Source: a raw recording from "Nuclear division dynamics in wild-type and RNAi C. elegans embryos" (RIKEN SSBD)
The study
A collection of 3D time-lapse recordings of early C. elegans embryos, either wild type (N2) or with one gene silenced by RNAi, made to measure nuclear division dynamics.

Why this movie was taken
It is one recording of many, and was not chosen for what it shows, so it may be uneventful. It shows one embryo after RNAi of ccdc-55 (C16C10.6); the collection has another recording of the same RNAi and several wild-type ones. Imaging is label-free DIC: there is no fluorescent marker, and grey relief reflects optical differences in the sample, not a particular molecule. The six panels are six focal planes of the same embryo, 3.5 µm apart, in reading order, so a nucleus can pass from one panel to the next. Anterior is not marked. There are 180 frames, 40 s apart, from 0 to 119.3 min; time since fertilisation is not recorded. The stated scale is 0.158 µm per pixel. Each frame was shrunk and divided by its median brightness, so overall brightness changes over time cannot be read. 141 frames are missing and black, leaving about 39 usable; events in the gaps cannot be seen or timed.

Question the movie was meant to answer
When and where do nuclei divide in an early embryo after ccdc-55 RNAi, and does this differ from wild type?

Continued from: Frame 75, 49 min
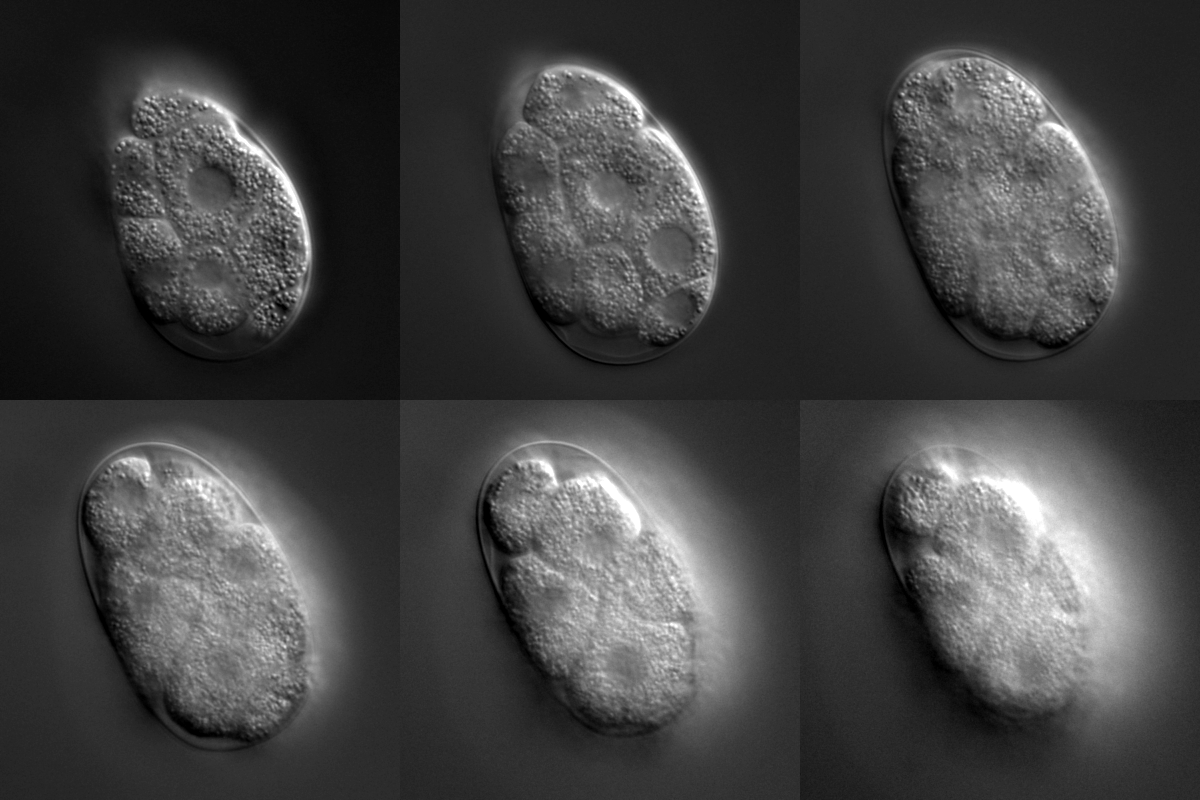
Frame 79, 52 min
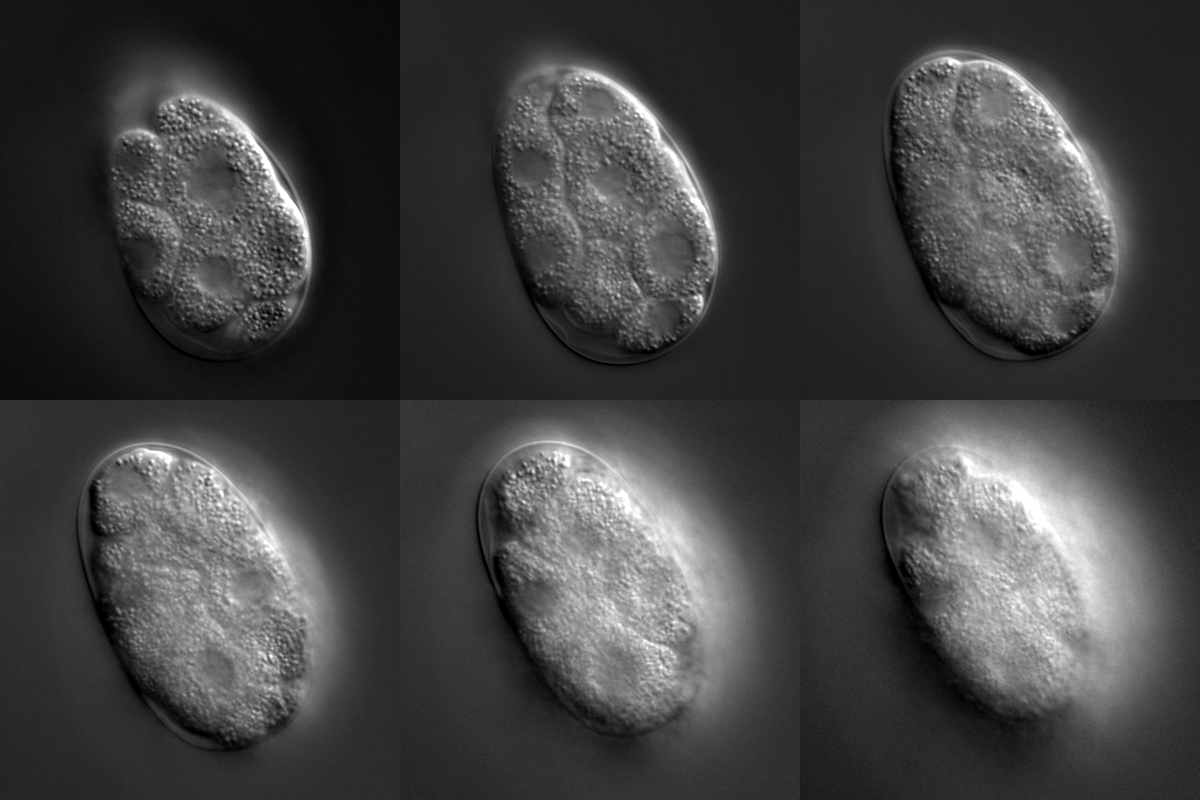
The AB descendants have left mitosis and are settling into interphase, while the slower lineages still have not divided. Along the flank, patches that were blurred three minutes ago are now round, granule-free nuclei. Their envelopes have probably sealed around decondensing chromosomes, and import is swelling them. This supports the earlier reading that the third AB division had just finished.

The anterior AB cells have also flattened together: the deep clefts and fluid spaces between them have narrowed, and a long, continuous border now separates the flank cells from the inner row. Falling cortical tension and renewed adhesion probably drive this, as after earlier rounds.

Presumed MS, E and P3 keep large nuclei, so none has visibly broken down its envelope. In wild type, MS and E divide next, a few minutes after the AB cells, followed by C and then P3. Their still being in interphase is therefore expected, and gives no evidence of a ccdc-55 RNAi delay.

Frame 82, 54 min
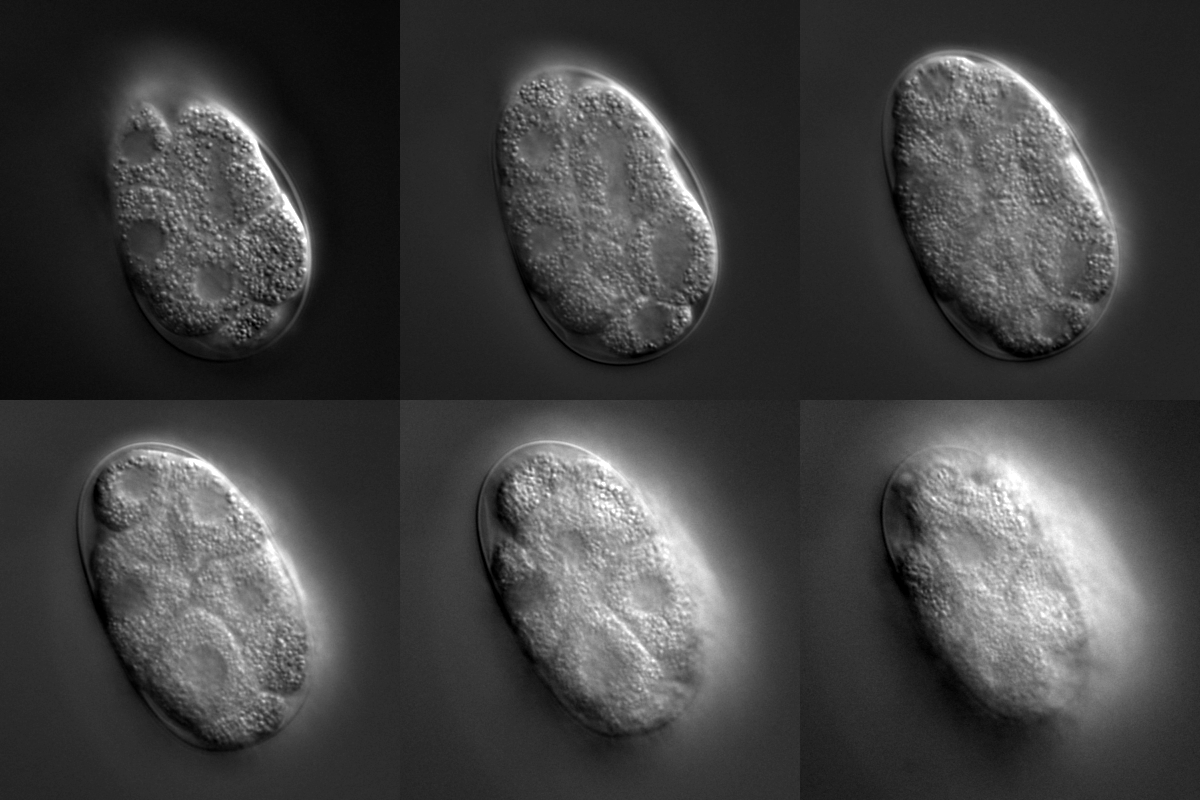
Presumed MS has probably entered mitosis, and presumed E may be close behind. The inner cell's round nucleus has gone since 52 min. An elongated granule-poor zone now runs roughly along the anterior-posterior axis in the upper planes, as expected when the envelope breaks down and a spindle excludes yolk. No furrow or new boundary yet shows that this cell has divided. In E, the clear area has enlarged into an oval with a softer edge, suggesting late prophase or envelope breakdown, although a changed position in depth could contribute.

Presumed P3 keeps a round, well-outlined nucleus, and the large deep posterior cell, presumably C, also retains one. Several AB nuclei are clearer, including two at the anterior end, supporting continued recovery from division.

MS slightly leading E is wild-type order. MS loses its nucleus 47 to 49 minutes after the first furrow, against about 43 to 44 minutes in two wild-type embryos, so this embryo runs up to about a tenth slower. A cooler slide could cause that as easily as ccdc-55 RNAi.

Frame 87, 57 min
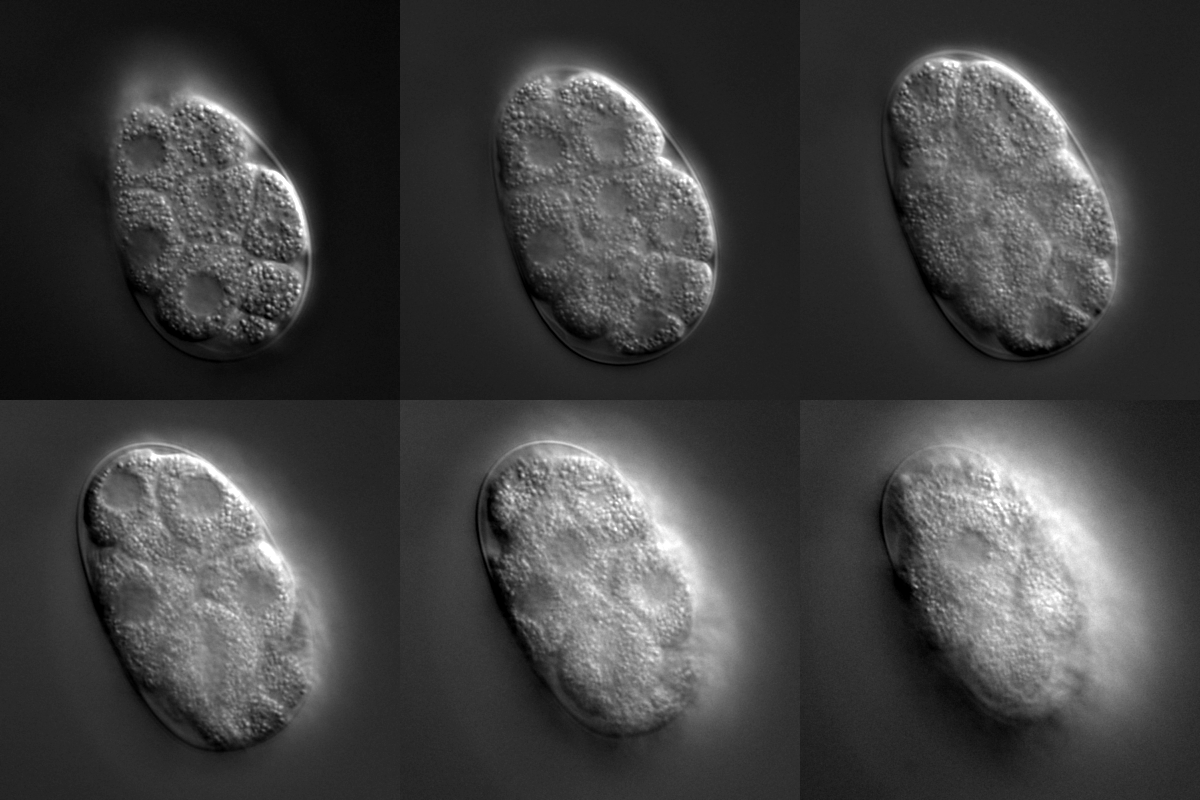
Presumed MS and E have both divided, and presumed C has entered mitosis, giving probably fourteen cells. The elongated clear zone in MS has been replaced by two round nuclei spaced along the anterior-posterior axis, confirming the earlier spindle reading. E's large oval clear area is now split between two rounded cells by a deep, complete border, one of them next to P3. Softer outlines around the E nuclei suggest that their envelopes are still re-forming, so E probably trailed MS slightly.

In the large deep posterior cell, the round nucleus has given way to a granule-poor band along its length, probably a spindle. Entering mitosis after MS and E, but before P3, strengthens its identification as C. P3 keeps an intact nucleus, while AB nuclei are mostly round and sharp, indicating interphase.

In wild type, E's daughters are the two gut founders that later ingress at gastrulation. The order MS, E, then C matches wild type, with no evident ccdc-55 RNAi delay.

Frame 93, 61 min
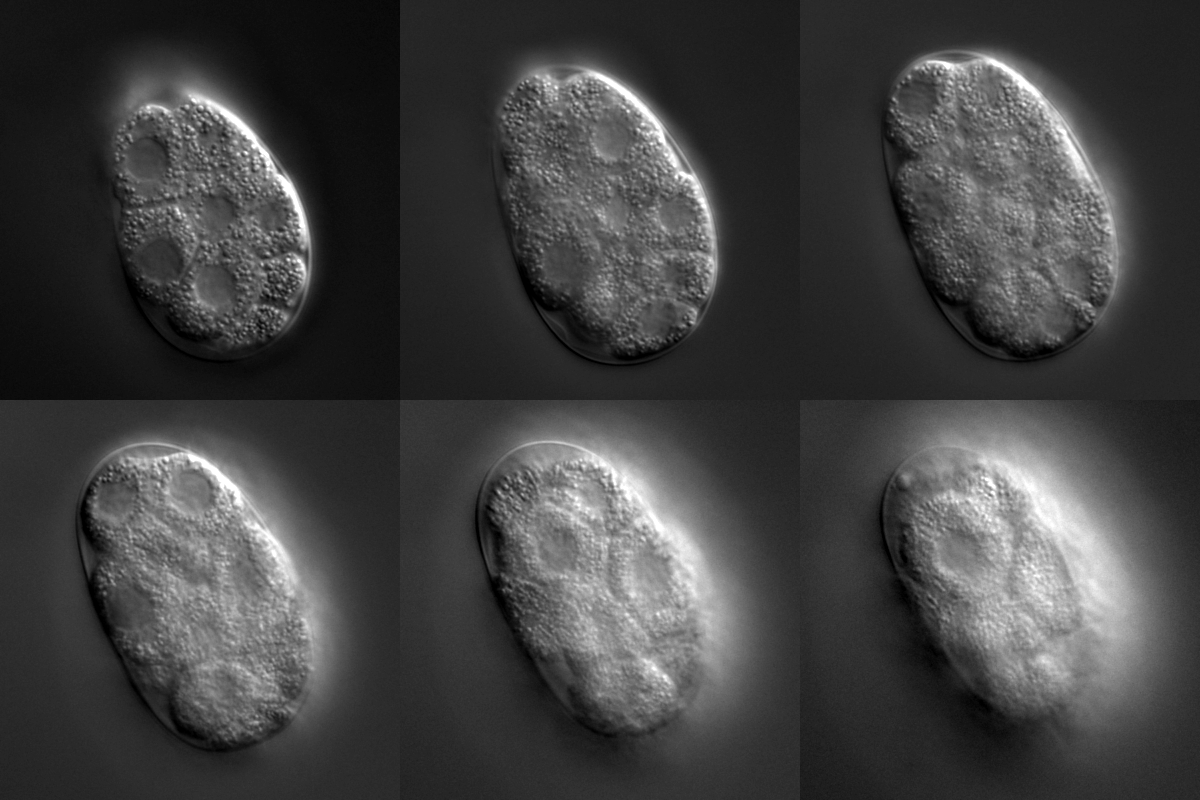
Presumed C has probably completed its division, taking the embryo to about fifteen cells, while P3 and the AB descendants remain in interphase. The granule-poor band that ran along C is gone. In the same deep planes, a rounded posterior cell now bulges behind a curved border with a softly outlined clear area, probably a daughter whose nucleus is re-forming. Its sister cannot be picked out confidently, so the division axis is uncertain.

P3 keeps a round nucleus, as expected of the germline cell, which divides last in this round in wild type. Presumed E's daughter on the flank now shows a rounder nucleus, supporting recovery from mitosis.

Elsewhere, several nuclei look larger and sharper, particularly one on the opposite flank and one in the deepest planes, consistent with continued import. Cells along E's flank have flattened and their clefts have softened, probably through falling tension and renewed adhesion. C before P3 is wild-type order, with no evident ccdc-55 RNAi delay.

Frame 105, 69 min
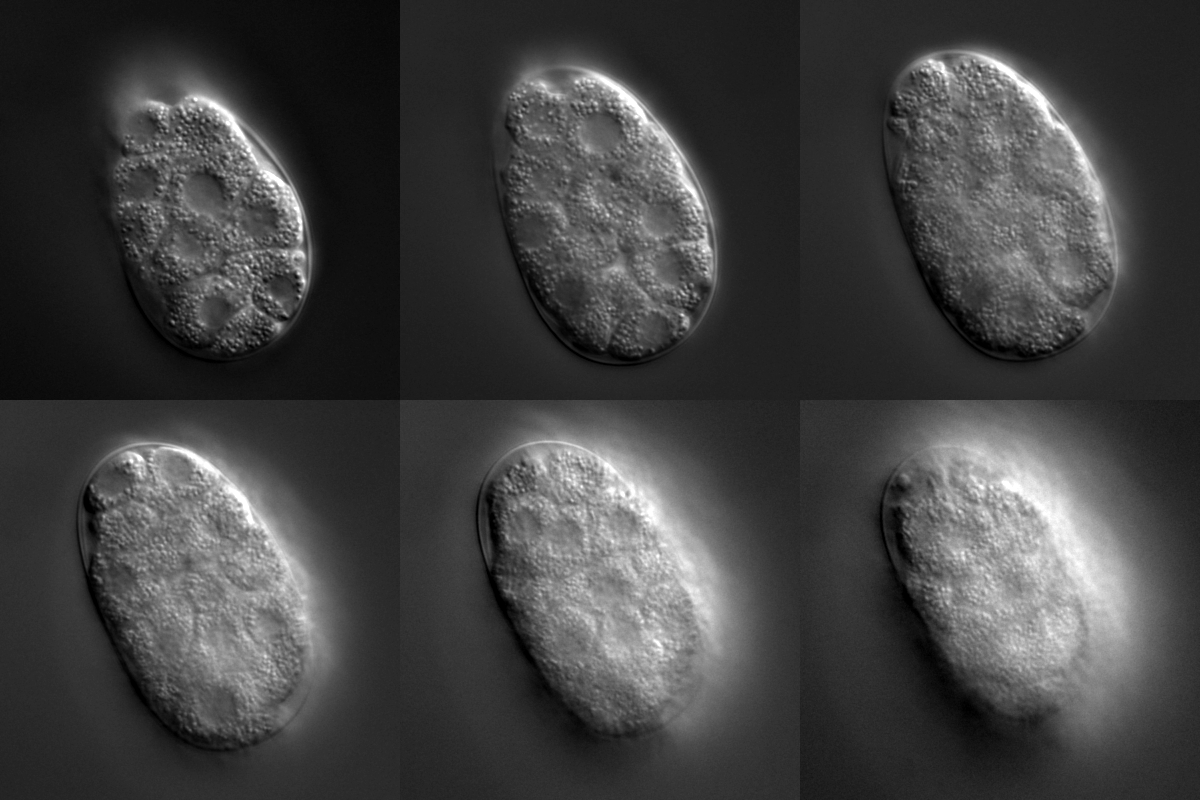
The AB descendants have gone through their fourth round of division, and P3 has probably divided too, bringing the embryo to about 24 cells. At 63 min several AB nuclei were at their largest and had fuzzy edges, as expected in late prophase, so this mitosis fell between then and now. The large nucleus in the deepest plane has gone. One plane above, two smaller, round clear nuclei sit side by side near the anterior, as expected of recently formed daughters. Some anterior nuclei are still blurred, so some cells may be rebuilding envelopes.

P3's clear area looked uneven at 63 min. Two small posterior cells, each with its own compact nucleus, now lie there, one newly visible in the uppermost plane beside presumed Ep and one at the posterior tip. These are probably P4 and D, the last division of this round, after C, as in wild type.

Large, sharp nuclei in the upper planes fit MS and E daughters still in interphase. The posterior cells fill the former space under the shell, suggesting repacking. This AB round came roughly 15 to 20 minutes after the last, close to wild type.

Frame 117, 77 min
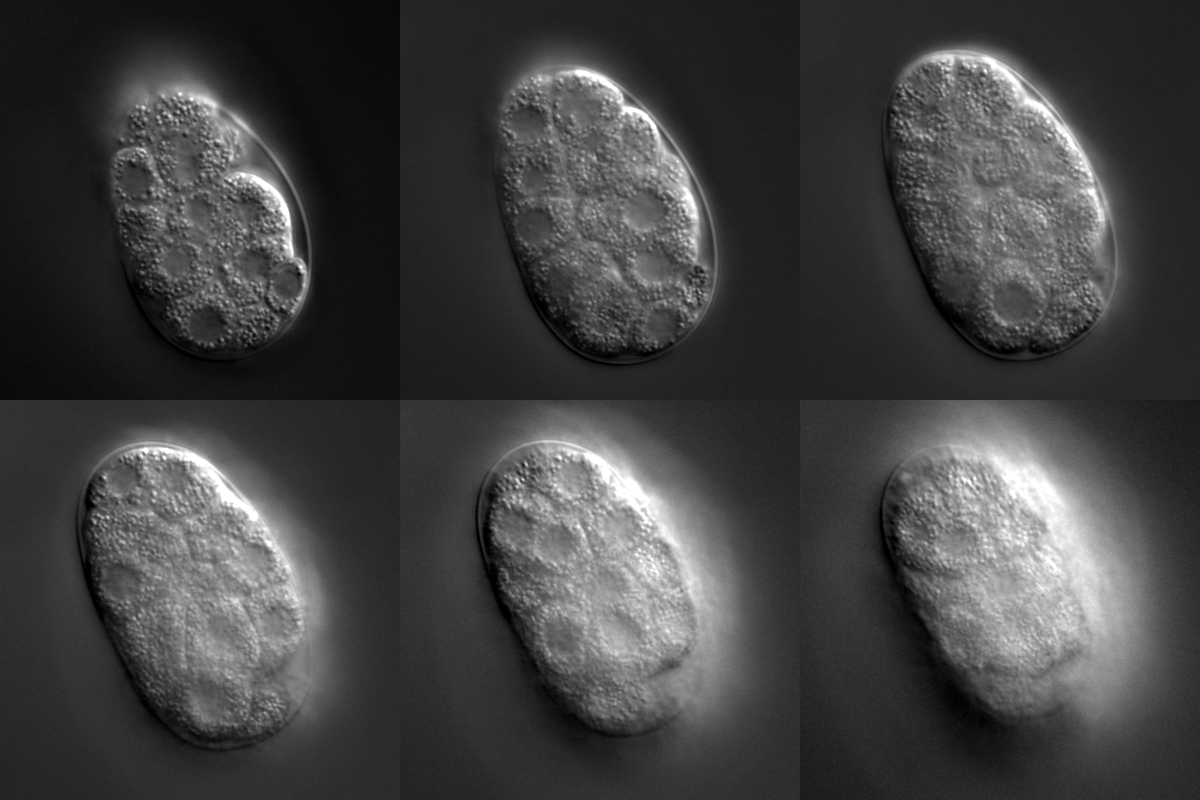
The two presumed MS daughters have entered mitosis nearly together and are probably now in cytokinesis, which would give about 26 cells. At 71 min, the two large anterior nuclei in the upper planes were still sharp. By 75 min one had given way to a clear band running roughly anterior-posterior and the other to a larger, soft-edged oval, so both envelopes had probably broken down as spindles formed. Now a deep cleft and rounded bulges mark this flank, with only blurred patches where the large nuclei were, though not every daughter can be traced.

AB descendants have moved the other way: deep nuclei that were small or indistinct are now round and clearer, supporting a recent fourth AB division. A large nucleus in the middle planes near the posterior, perhaps a C daughter, has become sharper, possibly nearing mitosis. The two small posterior cells, presumed P4 and D, keep separate nuclei.

Presumed E daughters remain in interphase, as expected from their lengthened cycle in wild type, where they start to move inside at the 26-cell stage (PMC3583717). Here Ea's nucleus has left the uppermost plane and lies about 2 µm farther from the flank than at 69 min, at most a first hint of that movement. The MS cycle of roughly 20 minutes shows no clear ccdc-55 RNAi delay.

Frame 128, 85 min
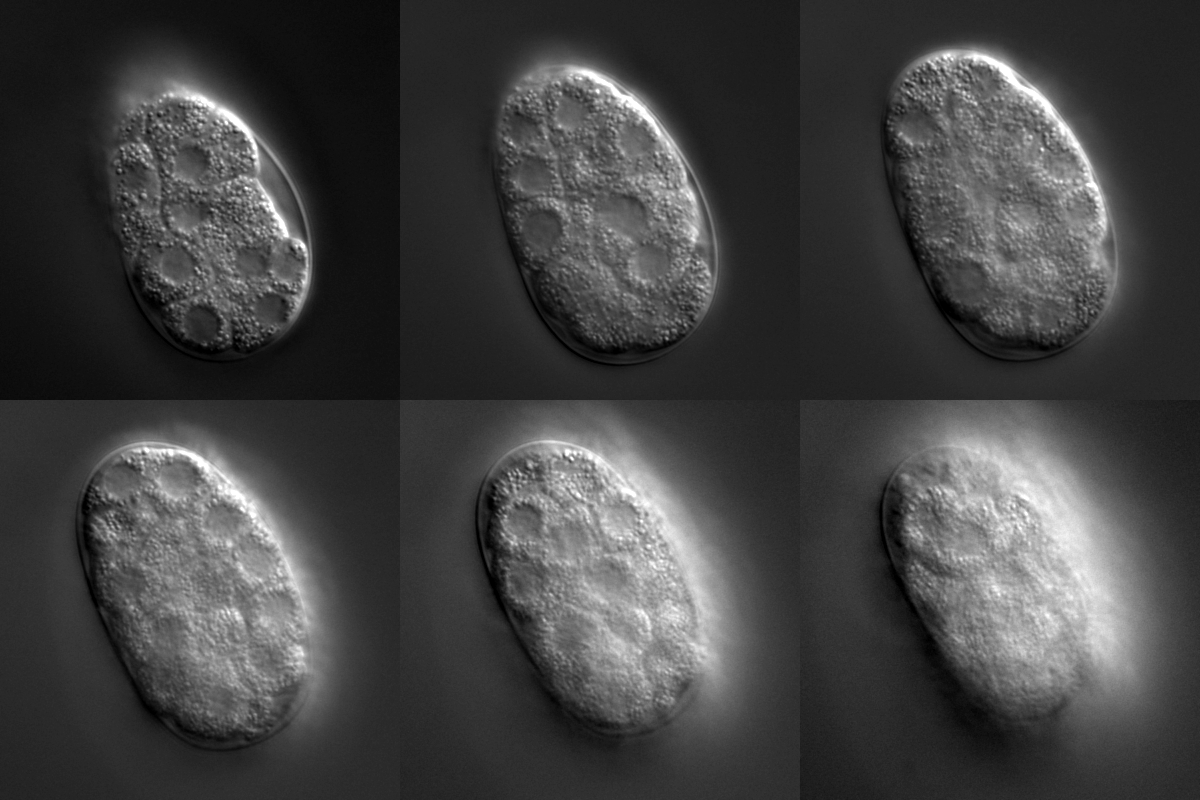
At least one presumed C daughter has probably divided, the MS granddaughters are back in interphase, and the E daughters still wait. The large posterior nucleus in the middle planes survived to 79 min but was gone by 82 min, where granules lay in curved arrays around diffuse clear zones, as around a spindle or aster. A round nucleus now lies along the nearby flank, probably in a daughter. This supports the earlier suggestion that the C nucleus was nearing mitosis, roughly 20 to 25 minutes after C divided, close to wild type.

On the MS flank, the deep cleft has shallowed and round nuclei have sharpened, as expected after cytokinesis. Presumed E nuclei remain intact, consistent with their lengthened cycle. Ea's nucleus has shifted about 3 µm farther from the flank since 77 min, while the small posterior cells keep their place at the surface, so Ea may be starting to move inside; its depth has not changed. Several anterior and deep AB nuclei are clearer or larger, fitting interphase before their next round.

Presumed P4 and D keep separate nuclei; one has flattened against its neighbour and the other has shifted to a shallower plane, probably displaced by the C division. No clear ccdc-55 RNAi delay appears.

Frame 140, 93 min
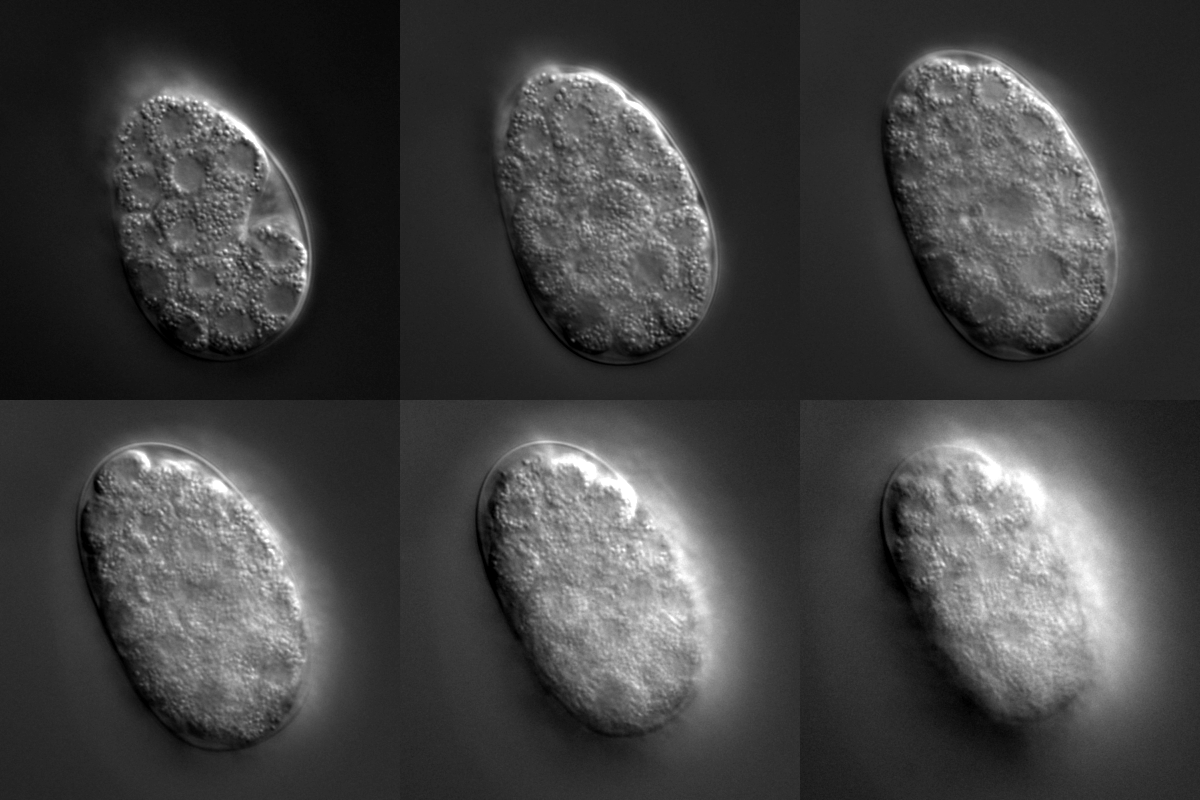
The AB descendants have probably entered their fifth round of division, and many have already divided. Several sharp nuclei in the deep anterior planes have gone or blurred since 85 min, and the anterior cells have rounded, opening clefts and fluid space under the shell, as in earlier rounds. In shallower planes the anterior now holds more, smaller round nuclei, including two side by side that could be new sisters re-forming their envelopes. If all sixteen AB cells divide, the embryo would reach just over 40 cells. This round comes roughly 25 minutes after the last, with no clear ccdc-55 RNAi delay.

Two large interior nuclei near mid-length are probably the E daughters. Ea's now shows best one plane deeper, about 3.5 µm, and sits about 10 µm farther from the flank than at 61 min. MS granddaughters and P4 have stayed in the uppermost plane, so the whole embryo has not simply rolled. A cleft now opens on the flank Ea has left. This probably is gastrulation ingression, although cells closing over Ea are not resolved. Ea's nucleus is broad and soft-edged, perhaps nearing mitosis, while Ep's remains sharp. The small posterior cells keep intact nuclei.

